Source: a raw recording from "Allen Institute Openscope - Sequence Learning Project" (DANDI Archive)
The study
Head-fixed mice on a running wheel passively watch three 2 s greyscale natural movie clips (A, B, C) while four visual cortical areas are imaged at two depths each. Random-order sessions come before and after training on the fixed sequence A-B-C. The study asks whether cortical neurons come to predict a learned sequence, and whether this is common to several areas.

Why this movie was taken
It is one excerpt of many, not chosen for its content, from a random-order session with no earlier training on record, 41 min in. Awake male mouse 690567, 140 days old, Cux2-CreERT2;Camk2a-tTA;Ai93; two-photon imaging of anteromedial visual cortex (AM), 289 µm deep. GCaMP6f in upper-layer excitatory neurons brightens when a cell fires. Left: fluorescence. Right: same field as dF/F against each pixel's clip median, 0 to +107%, so steady brightness does not show. 142 frames over 59.32 s, about 0.42 s apart, each averaging 4 raw frames; 1.21 µm pixels; motion-corrected, smoothed; flickering speckle is noise. Stimuli run back to back, from 0.8 s every 2 s: grey, B, grey, B, B, A, grey, grey, B, B, C, A, A, A, grey, grey, A, B, C, C, B, A, B, C, grey, B, C, C, B, A. Running speed (3 s means) ranges from 0 to 50 cm/s, with 0 at about 18-24 s.

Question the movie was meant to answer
Which cells, if any, change in brightness, when, and is there any relation to the clips, grey screen or running?

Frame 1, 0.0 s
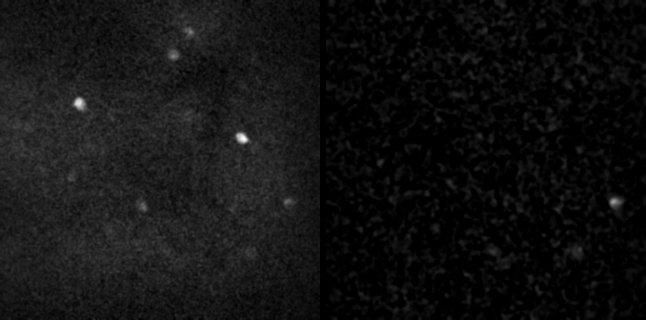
These are excitatory neurons of mouse anteromedial visual cortex, a higher visual area that in other work responds to visual motion and is often modulated by running. At 289 µm the Cux2-lineage cells probably lie in deep layer 2/3 or near the border with layer 4. When such a neuron spikes, calcium enters through voltage-gated channels and binds GCaMP6f. The sensor brightens quickly and fades over several hundred milliseconds, so brightness reports recent firing, with bursts far easier to see than single spikes. The random clips and grey screens probe whether cells prefer a given movie, or follow locomotion, before any sequence has been learned.

At this moment the population is mostly quiet. One neuron near the right side of the field stands well above its own median, so it has probably just fired; the screen has been grey for 1.2 s, so no clip is driving it. Two weaker rises below it are only marginally above noise. The two brightest somata show no dF/F signal, so they sit near their usual level, from strong expression, high resting calcium or sustained firing, which one frame cannot separate. Most other cells are invisible, as expected where sparse firing leaves GCaMP6f dim.

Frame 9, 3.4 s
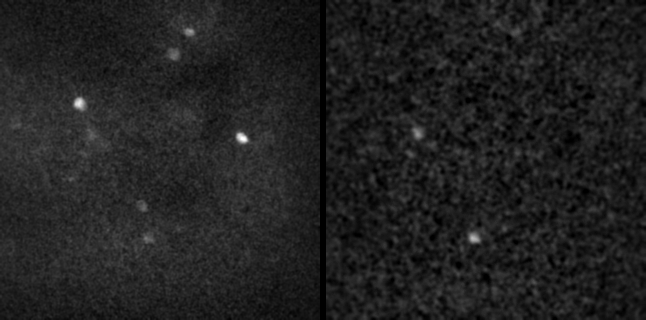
Different neurons take brief turns firing, and two join in shortly after clip B replaces grey. The first active cell fades within about a second, fitting GCaMP6f losing calcium after a short burst. A neuron beside the brighter right-hand soma is up at 2.1 s, during grey, and still up at 2.9 s, but gone by 3.4 s; having risen before B began at 2.8 s, it was not triggered by B.

At 3.4 s, about 0.6 s into B, two previously silent neurons rise together, one near the bright left-hand soma and one low in the field. The timing suits a response to B, but spontaneous or running-related firing could look the same, so later B repeats must decide.

The background between cells also lifts, by nearly the same amount over dim and bright tissue. That fits stray light from the screen, added evenly, better than neuropil (axons and dendrites) activity, which should scale with the labelled tissue. The two cells stand clearly above it.

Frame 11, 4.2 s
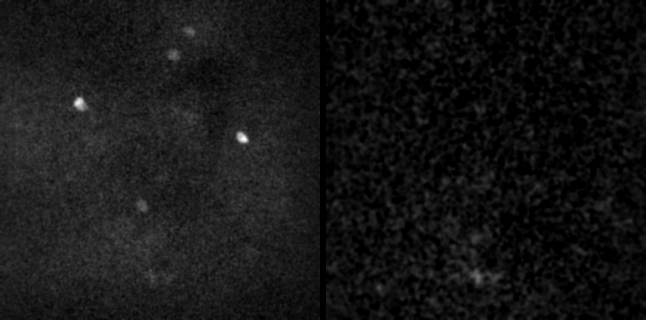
Activity passes quickly between neurons while clip B is still playing, as if each cell fires at one moment of the clip rather than throughout it. Both cells that rose at 3.4 s drop steeply by 3.8 s, and at 4.2 s only a weak trace remains at the lower one. Such a fast fall fits a short burst followed by calcium clearance and GCaMP6f unbinding. A mid-field neuron appears only at 3.8 s, 1 s into B, and is gone by 4.2 s. Below the lower cell another rises at 3.8 s and peaks at 4.2 s, 1.4 s into B; a fainter patch about 17 µm beside it is probably a neighbouring soma.

This staggering could reflect different preferred features in B, but one presentation cannot separate that from spontaneous firing.

The background lift has shrunk by about two thirds before B ends, so it does not last the clip. The upper pair keeps its brightness above that background, so nothing here suggests a depth shift.

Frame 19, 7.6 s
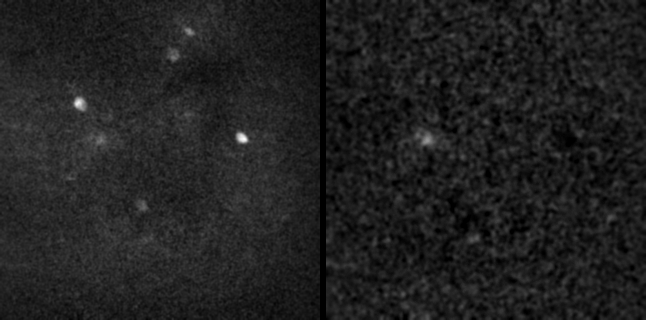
Neurons fire during grey as well as during the clips, so activity here is not simply movie-driven. As B ends, a ring-shaped soma at the left side shows briefly, its dark centre fitting GCaMP6f kept out of the nucleus. By 5.5 s, well into grey, the upper neuron of the pair I called steady is firing, as is a diffuse one below the bright left-hand soma; a weaker patch joins at the right by 5.9 s. Clip offset, running or spontaneous activity could drive them. The upper neuron fades by 7.2 s, but the diffuse one persists into the next B, probably through repeated spiking. Its blurred halo suggests dendrites or a soma out of focus.

At 7.2 s, 0.4 s into B, a low-field neuron rises weakly, apparently the same one that rose early in the first B. This modestly supports a B response, pending A and C. The background also lifts again during B, strengthening its link to the clip, though screen light remains possible.

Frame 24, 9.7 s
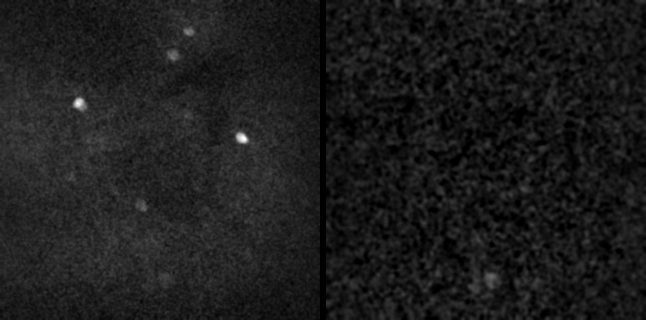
One low-field neuron returns at the same late point of B as before, while the early-B cell does not. Near the bottom, two adjacent patches rise at 8.4 s, 1.6 s into B. They lie where two neighbours rose late in the first B, and the left one is again the stronger, so a response to late B is possible. By 9.3 s both have fallen back; at 9.7 s, 0.9 s into the next B, the right-hand one is up alone, so they are probably separate cells.

The low-field neuron that rose early in the first two Bs fades by 8.4 s and shows no clear rise at 9.3 s, about 0.5 s into this B. A different neuron, right of centre, flashes then and is nearly gone by 9.7 s. This weakens the case for a reliable early-B response, though adaptation to back-to-back Bs could contribute. The diffuse neuron declines gradually and is gone by 9.7 s, consistent with its sustained firing stopping.

The background plunges around 8.4-8.8 s and recovers early in the new B while the bright somata hold steady. That argues against a depth shift; screen light following the clip's luminance seems more likely than neuropil.

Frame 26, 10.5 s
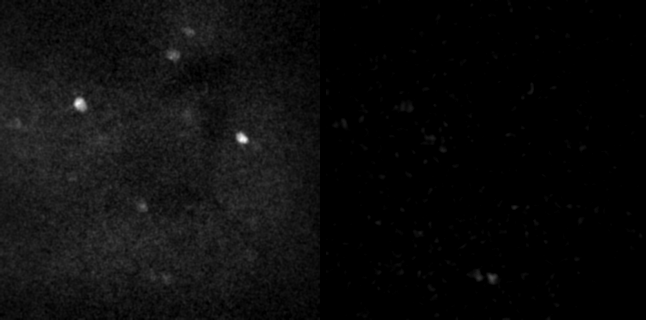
The left-hand cell of the low-field pair now peaks late in B for the third B in a row, while most of the population stays silent. It had fallen back to its resting level between presentations and climbs again to a peak at 10.1 s, 1.3 s into B, against 1.4 s and 1.6 s in the first two. This repetition favours firing tied to one moment of the clip, although three trials are few. Its right-hand neighbour leads at 9.7 s and both remain up at 10.5 s. GCaMP6f from a single short burst should have faded by then, so the neighbour, up for almost a second, probably spiked repeatedly. Their differing time courses favour two cells over one blurred structure.

At 10.5 s, about 1.7 s into B, a faint soma appears at the left side, where the ring-shaped cell showed as the first B ended. It is at the same place, so it may prefer the end of B, but the signal is weak.

The background drops sharply again at about the same point in B as last time, while the bright somata hold. This repetition strengthens the case for screen light, though clip-locked neuropil activity is not excluded.

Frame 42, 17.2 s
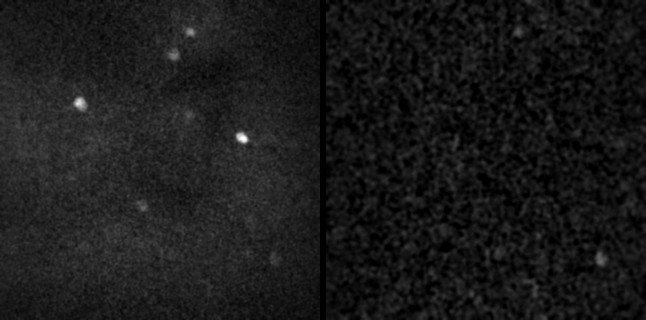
Firing shifts to a different set of neurons once clip A gives way to grey. First the left-side soma that was faint at 10.5 s peaks strongly at 10.9 s, just as B turns to A, and is fading at 11.8 s. The peak comes too early to be driven by A, so it strengthens a preference for the end of B. The low-field pair is silent by then, and little fires late in A.

By 13.5 s, 0.7 s into grey, the upper neuron of the upper pair has begun its strongest burst yet. It also fired soon after the earlier B-to-grey change, so it may respond to clip offset; it did not visibly re-fire when a second grey followed at 14.8 s. Its decay over 3 s outlasts GCaMP6f clearance, so spiking probably tapered. Running remains possible.

A low right-hand neuron also rises at 13.5 s, is nearly gone at 15.1 s, then climbs again to a peak at 16.4 s and lasts into B, suggesting separate bursts in unchanging grey. A second left-side cell joins at 13.5 s and is gone by 14.3 s.

The background is lowest late in A, fairly steady through grey and raised early in B, again favouring screen light.

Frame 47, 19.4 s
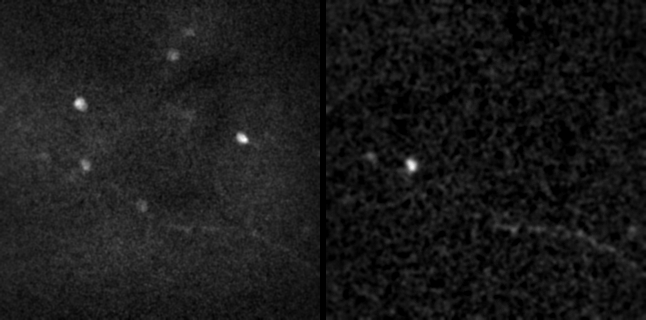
Activity passes to several new cells as clip B ends and repeats, just as the wheel comes to a stop at about 18 s. The low right-hand neuron and the upper neuron finish fading early in B. The right-hand cell of the low-field pair peaks at 18.1 s, 1.3 s into B, and is nearly gone by 18.9 s; its partner, which peaked at this phase in the first three Bs, rises only marginally.

At 18.5 s, 1.7 s into B, a left-side soma fires. It lies about 50 µm from the cell that peaked at the end of two earlier Bs, so it is a different neuron, and that cell stays silent this time. Another neuron near the active one rises weakly then and bursts strongly by 19.4 s, early in the next B, as the first fades.

A thin process, at least about 190 µm long, also lights up along its length from 18.5 s and persists to 19.4 s. Its beads suggest an axon with boutons, though a dendrite is possible; no parent soma is identifiable. Stopping could have influenced these cells, but one stop cannot separate that from B.

The background dips again in late B, while these cells rise against it.

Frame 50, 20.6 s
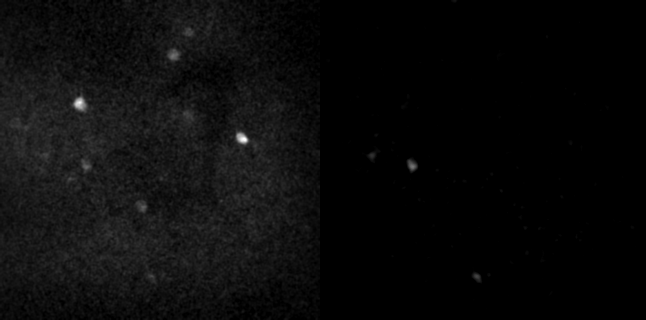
The neurons keep taking brief turns firing while the mouse stands still, so running is not required for this activity. At 20.2-20.6 s, 1.4-1.8 s into B, the left-hand cell of the low-field pair peaks again. It has now risen clearly at this late phase in four of five Bs and at no other time, so a late-B response is becoming likely, and it works without locomotion. Its right-hand partner, active in the previous B, stays silent.

The left-side neuron that burst early in this B loses much of its signal by 19.8 s but then levels off through 20.6 s, so it probably kept spiking at a lower rate after the burst. Its weaker neighbour lingers without a new clear peak.

The long process fades by 20.2 s. A compact spot on its course brightens at 19.8 s, outlasts it and is nearly gone by 20.6 s. This may be a separate soma; rising so late, it is unlikely to be the process's source.

The background falls again in late B while the bright somata hold, as before.

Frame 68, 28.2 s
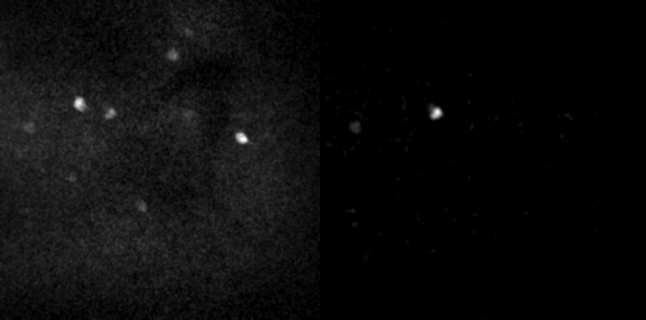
The population goes nearly silent through clip C and the first of three consecutive A clips, then several neurons fire as the mouse starts running again after about 24 s. One exception during C is a faint neuron in the lower right corner, up at 22.3-22.7 s, 1.5-1.9 s into the clip. The left-side neuron's prolonged activity ends by 21.9 s, with only a faint trace at 23.1 s, and almost nothing stands out at 24.4 s, late in A.

By 24.8 s, just as the second A begins, one neuron beside the upper pair and one on the right are already bright; another right-hand cell joins at 25.2 s. The first two probably began firing too early for this A to have driven them, so renewed running or arousal is the likelier cause, though speed is known only as 3 s means. The brightest right-hand one persists to 26.9 s.

By 28.2 s, 1.4 s into the third A, a neuron beside the bright left-hand soma fires strongly, and a broader left-side soma rises weakly. The strongly firing cell was silent at this phase in earlier As, so A alone does not reliably drive it.

The background is again low late in A and higher as the third begins, fitting screen light.

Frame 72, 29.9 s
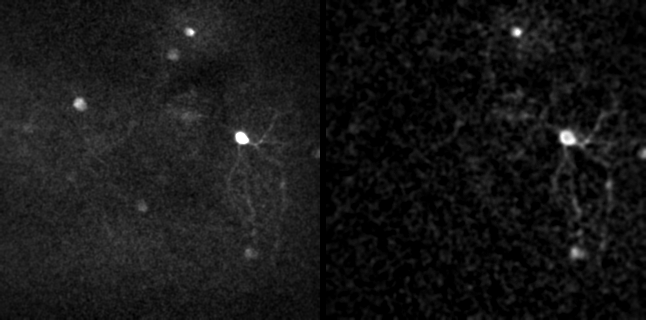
Several neurons fire as the third A gives way to grey at 28.8 s, and one bursts strongly enough to reveal its dendritic tree. The cell beside the bright left-hand soma is almost silent by 29.0 s, while a right-edge neuron is up at 29.0-29.4 s and weaker by 29.9 s.

The upper neuron of the upper pair rises at 29.4 s and strengthens at 29.9 s, a third rise soon after a clip-to-grey change, strengthening the offset idea. A low right-hand neuron also lights up at 29.9 s, but it lies about 30 µm from the one that fired in the earlier greys, so it is another cell. Running has resumed, so locomotion could still contribute.

Between 29.4 and 29.9 s the bright right-hand soma surges, its nucleus dark, and branches light up around it. Backpropagating spikes probably opened dendritic calcium channels there, and the surge shows its sensor was not saturated earlier. The bright left-hand soma dips only about 6%, within its usual frame-to-frame variation, so a depth shift is not needed to explain the branches.

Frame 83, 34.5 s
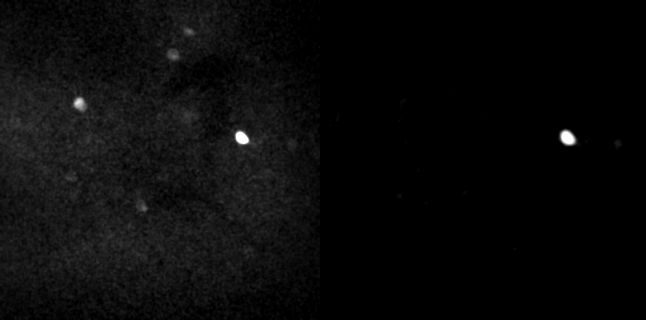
The bright right-hand neuron keeps a high calcium level through four seconds of unchanging grey and into clip A, so no clip is needed to sustain it. Its dendrites dim by 30.7 s, relight at 31.6-32.0 s and fade by 32.8 s, leaving a short stump, while its soma stays bright at 34.5 s. The relighting points to a second burst, and the bright left-hand soma holds fairly steady meanwhile, against a depth shift. Thin dendrites clear calcium faster than the bulkier soma, so waning or slower firing could leave only the soma visible. The soma saturates the display, hiding its peak and its dark nucleus, but its saturated area is already shrinking after 32 s.

The upper neuron stays up to about 31.6 s, then fades almost completely by 32.8 s, without an obvious new rise at the second grey, as before. The low right-hand neuron is gone by 31.6 s.

A right-side neuron rises at 33.2 s, 0.4 s into A, and peaks at 33.7 s. It is not one of the right-side cells that lit as running resumed, and it did not fire in the three preceding As, so a reliable response to A is not supported. The background again falls late in A.

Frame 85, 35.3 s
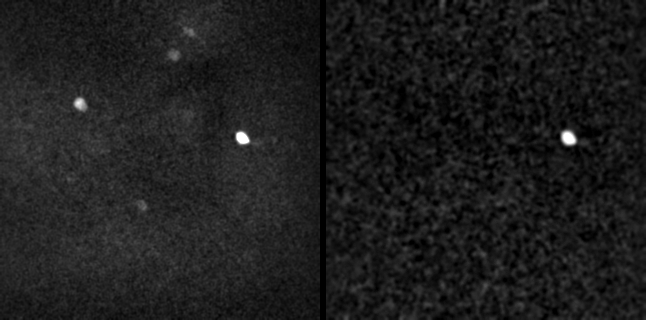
The bright right-hand neuron carries high calcium across the change from clip A to B at 34.8 s, now more than five seconds after its surge began, but it is running down, while almost nothing else fires. Its saturated core has shrunk to about a third of its area at 32.0 s, and the visible somatic rise has fallen by almost half. A single GCaMP6f transient should have faded faster, so slow clearance of a heavy calcium load, sparse continued spiking, or both are at work. Only a weak stump of process remains beside the soma, with no sign of another burst relighting the tree.

The right-side neuron that flashed during A dwindles to a trace by 34.9 s and is lost in noise at 35.3 s. The low-field neuron that rose about 0.5 s into the first two Bs shows no clear rise at that phase now, further weakening an early-B response.

The background lifts across the whole field as B begins, while the bright left-hand soma holds, again favouring screen light over local firing.

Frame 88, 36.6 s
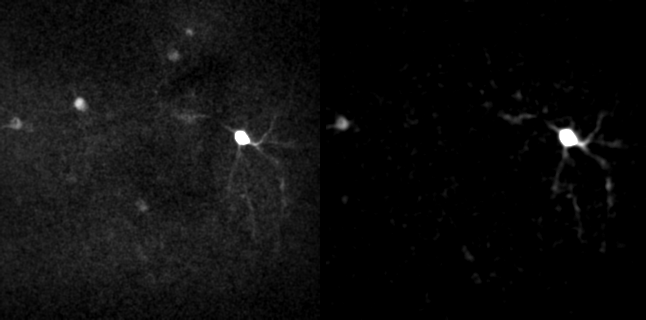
The bright right-hand neuron fires a fresh burst late in clip B, strong enough to load its dendrites with calcium again. Only a short process shows 1 s into B, but by 36.2 s several branches light up out to distant segments, and they remain up at 36.6 s. Backpropagating spikes probably spread through the tree, its gaps falling where branches leave the focal plane. The other bright somata hold steady, arguing against a depth shift. This third dendritic episode comes during B, the earlier two during grey, so no single stimulus explains them. The soma had been declining until 35.3 s and climbs back to its earlier peak by 36.6 s, so this is new spiking, not slow clearance.

The far-left soma rises faintly at 36.2 s and clearly by 36.6 s, 1.8 s into B. It is at the same place as the cell seen at the end of the first and third Bs, so its end-of-B preference gains support. The left-hand cell of the low-field pair also rises weakly at 36.2 s, its usual late phase.

The background falls again late in B, sharpening the final view, but the branches were already lit before that drop.

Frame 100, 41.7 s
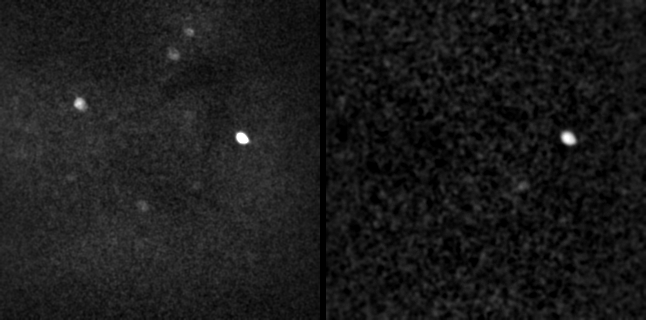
The bright right-hand neuron winds down through two C clips and into B, with no sign of another large burst. Its distant branches are mostly dark by 37.4 s and the last stump by about 39 s, fitting rapid calcium clearance from thin dendrites. The soma fades far more slowly and steadily, its saturated area shrinking until 41.7 s, when it is dimmer but still well above its median. A decline of several seconds without bumps suggests slow clearance of a heavy calcium load, perhaps with GCaMP6f itself buffering calcium; tapering spikes remain possible.

A faint corner neuron rises in both C clips, at 38.3-39.1 s late in the first and again at 39.5-40.4 s in the second, and is gone soon after C gives way to B. It sits where one rose late in the earlier C, so it has now answered all three Cs and nothing else, the best sign yet of a cell that prefers one clip.

The late-B far-left soma fades within 1.5 s. A right-edge neuron is up at 37.4 s and gone by 38.3 s. A neuron right of centre peaks at 41.2 s, 0.4 s into B; the same cell flashed at this phase in the third B but not in the others, so it is at best an unreliable B response.

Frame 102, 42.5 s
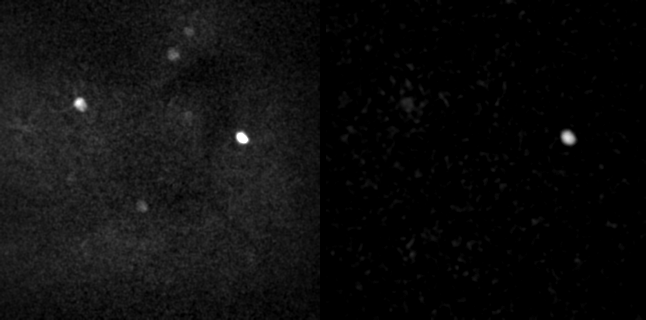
The bright right-hand neuron goes on losing calcium through the second half of clip B. Its soma dims a little more by 42.5 s and no dendrites relight. The previous B ended with a burst in this cell at the same phase, so that burst was not a fixed late-B response. The smooth decline still fits slow clearance, though sparse, tapering spikes could be hidden within it.

The neuron right of centre that peaked 0.4 s into B weakens by 42.1 s and is lost by 42.5 s, consistent with a brief, small burst. The far-left end-of-B neuron stays at rest; the faint left-side patch at 42.1 s is a different cell, about 15 µm away. The left-hand cell of the low-field pair rises only marginally at 42.1 s, 1.3 s into B. Both late-B candidates therefore fail or nearly fail on this trial, so neither answers every B.

The background drops sharply late in B again, favouring screen light. The bright left-hand soma now stands about 18% above its usual level, too weakly to call a burst.

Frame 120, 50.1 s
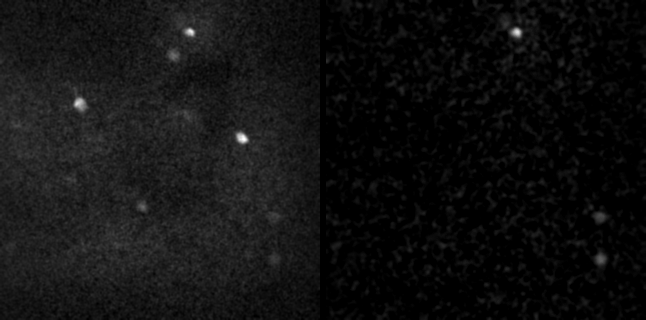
The upper neuron of the upper pair has fired again after a clip gives way to grey, rising within 0.8 s of C ending at 48.8 s. Its rises have now followed all four clip-to-grey changes, after A, B and C alike, so a response to clip offset, perhaps rebound from suppression during movies, looks more likely than chance or running. Two low right-hand neurons are also up; the lower is the cell that burst twice in the greys from 12.8 to 16.8 s.

The bright right-hand neuron finishes its smooth decline, reaching a trace by 46.3 s and its median by about 48.4 s, some eleven seconds after its last dendritic burst. This fits slow calcium clearance, with tapering spikes possible.

The far-left neuron bursts strongly again at the end of B, up by 46.7 s and peaking at 47.1 s as C starts. The left-hand cell of the low-field pair also rises at 46.3 s, 1.5 s into B, and the corner neuron rises weakly in C at 47.5 s, its fourth C of four. A mid-field neuron peaks at 43.3 s, 0.5 s into A, and fires again 1.1 s into B, as it did in the first B. The diffuse patch below the bright left-hand soma is up in A and nearly gone by 45.0 s.

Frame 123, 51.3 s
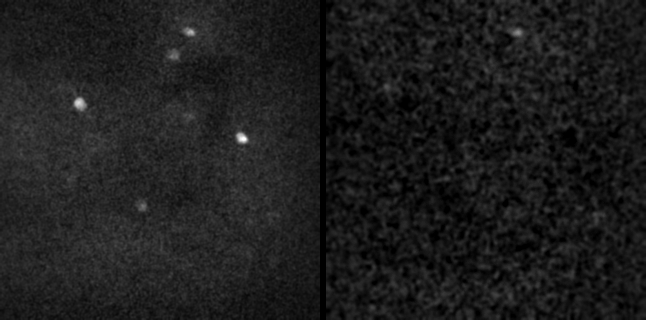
The neurons that fired during grey are losing calcium as clip B takes over at 50.8 s, and no new cell joins clearly by 0.5 s into it. The upper neuron is already declining by 50.5 s, before grey ends, and weakens further by 51.3 s. This again fits a brief burst after clip offset, not firing sustained throughout grey. The two low right-hand neurons follow different courses: the lower one declines steadily and is almost gone by 50.9 s, while its neighbour dips and then rises again at 50.5 s, a second burst, before falling to a trace at 51.3 s. They therefore probably spiked independently.

The low-field neuron that rose at this phase in the first two Bs shows no clear rise, weakening an early-B response further.

The background dips around B's onset, then lifts everywhere except at the bright right-hand soma, which stays dark in dF/F. Added light would be a tiny fraction of that soma's brightness, so this favours an additive source, screen light or diffuse neuropil, over widespread somatic firing.

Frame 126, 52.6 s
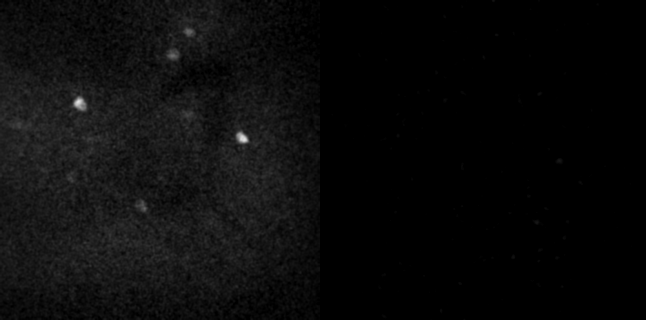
The population falls almost silent through the rest of clip B. The upper neuron's calcium drains from a weak rise at 51.7 s to a trace at 52.2 s, and by 52.6 s it is lost. It does not fire again during B, so its whole episode still fits one burst after clip offset followed by GCaMP6f decay.

Neither late-B candidate answers this time: the left-hand cell of the low-field pair stays at rest, and the far-left neuron is not above noise at 1.8 s. Both had responded in the previous B, so their firing is selective in timing but fails on some trials, as cortical responses often do. One low patch right of centre appears faintly at 52.2 s and barely survives at 52.6 s, too weak to call firing.

The background collapses between 52.2 and 52.6 s, at the same late point as in earlier Bs, while the bright somata stay bright. Such an abrupt, field-wide fall again favours screen light over neuropil. It also pushes dF/F below its display floor, so small cellular rises could now be hidden.

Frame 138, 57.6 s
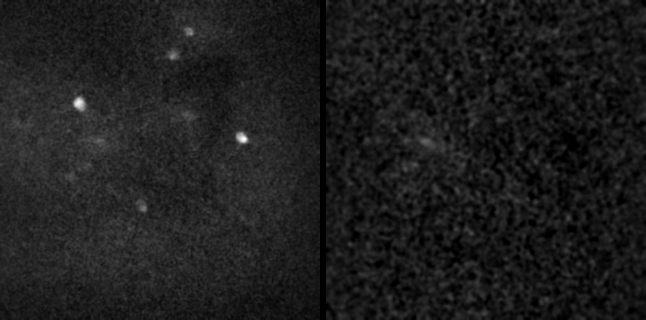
The corner neuron at lower right fires in step with the two C clips: it is up by 54.3 s, 1.5 s into the first C, dips around the change of clip, peaks again by 56.0-56.4 s in the second, and is almost gone as B starts at 56.8 s. With the earlier Cs it has now risen in all six C presentations and in no A, B or grey, usually late in the clip, so a preference for C is well supported for this minute. It did so here while the wheel was almost still (2 cm/s over 54-57 s), so running is not required.

The upper neuron of the upper pair shows a small rise at 54.3 s, late in C with no grey before it, and is silent by 55.1 s. My offset idea therefore needs softening slightly: large rises follow clip-to-grey changes, but a weak one can occur without them.

By 57.6 s, 0.8 s into B, the diffuse patch below the bright left-hand soma rises again, with a fainter patch beside it. Its blurred shape suggests dendrites or a soma out of focus. It has previously been active in grey and A, so B is not its sole trigger.

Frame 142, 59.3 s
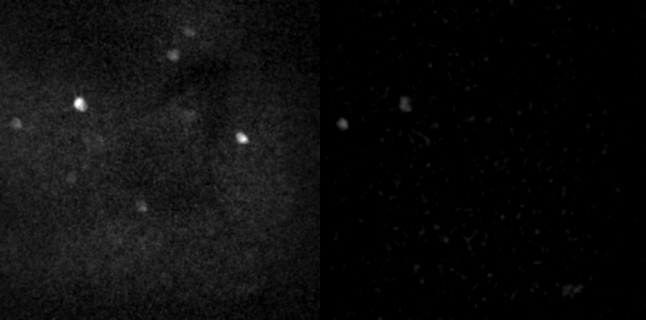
The bright left-hand neuron fires its clearest burst of the movie late in clip B, filling both its soma and dendrites with calcium. At 58.1 s, 1.3 s into B, two processes and the soma's rim light up. By 58.5 s the soma is brighter while the branches fade, and only a weakening soma remains at 59.3 s. Thin dendrites probably load and clear calcium faster than the bulkier soma. The bright right-hand soma holds steady, arguing against a depth shift. The diffuse patch below spreads at 58.1 s, then fades.

The far-left neuron rises faintly at 58.5 s, peaks at 58.9 s as A begins and drops steeply by 59.3 s. Its rise began before A, so A did not trigger it. It has now fired at the end of five of ten Bs, whether A, C or grey followed, and at no other time, so an end-of-B response is likely although it fails on half the trials. The left-hand cell of the low-field pair also rises weakly at 58.1-58.5 s, its usual phase. The left-hand neuron's own burst has no such record in earlier Bs. The background dips late in B again, favouring screen light.

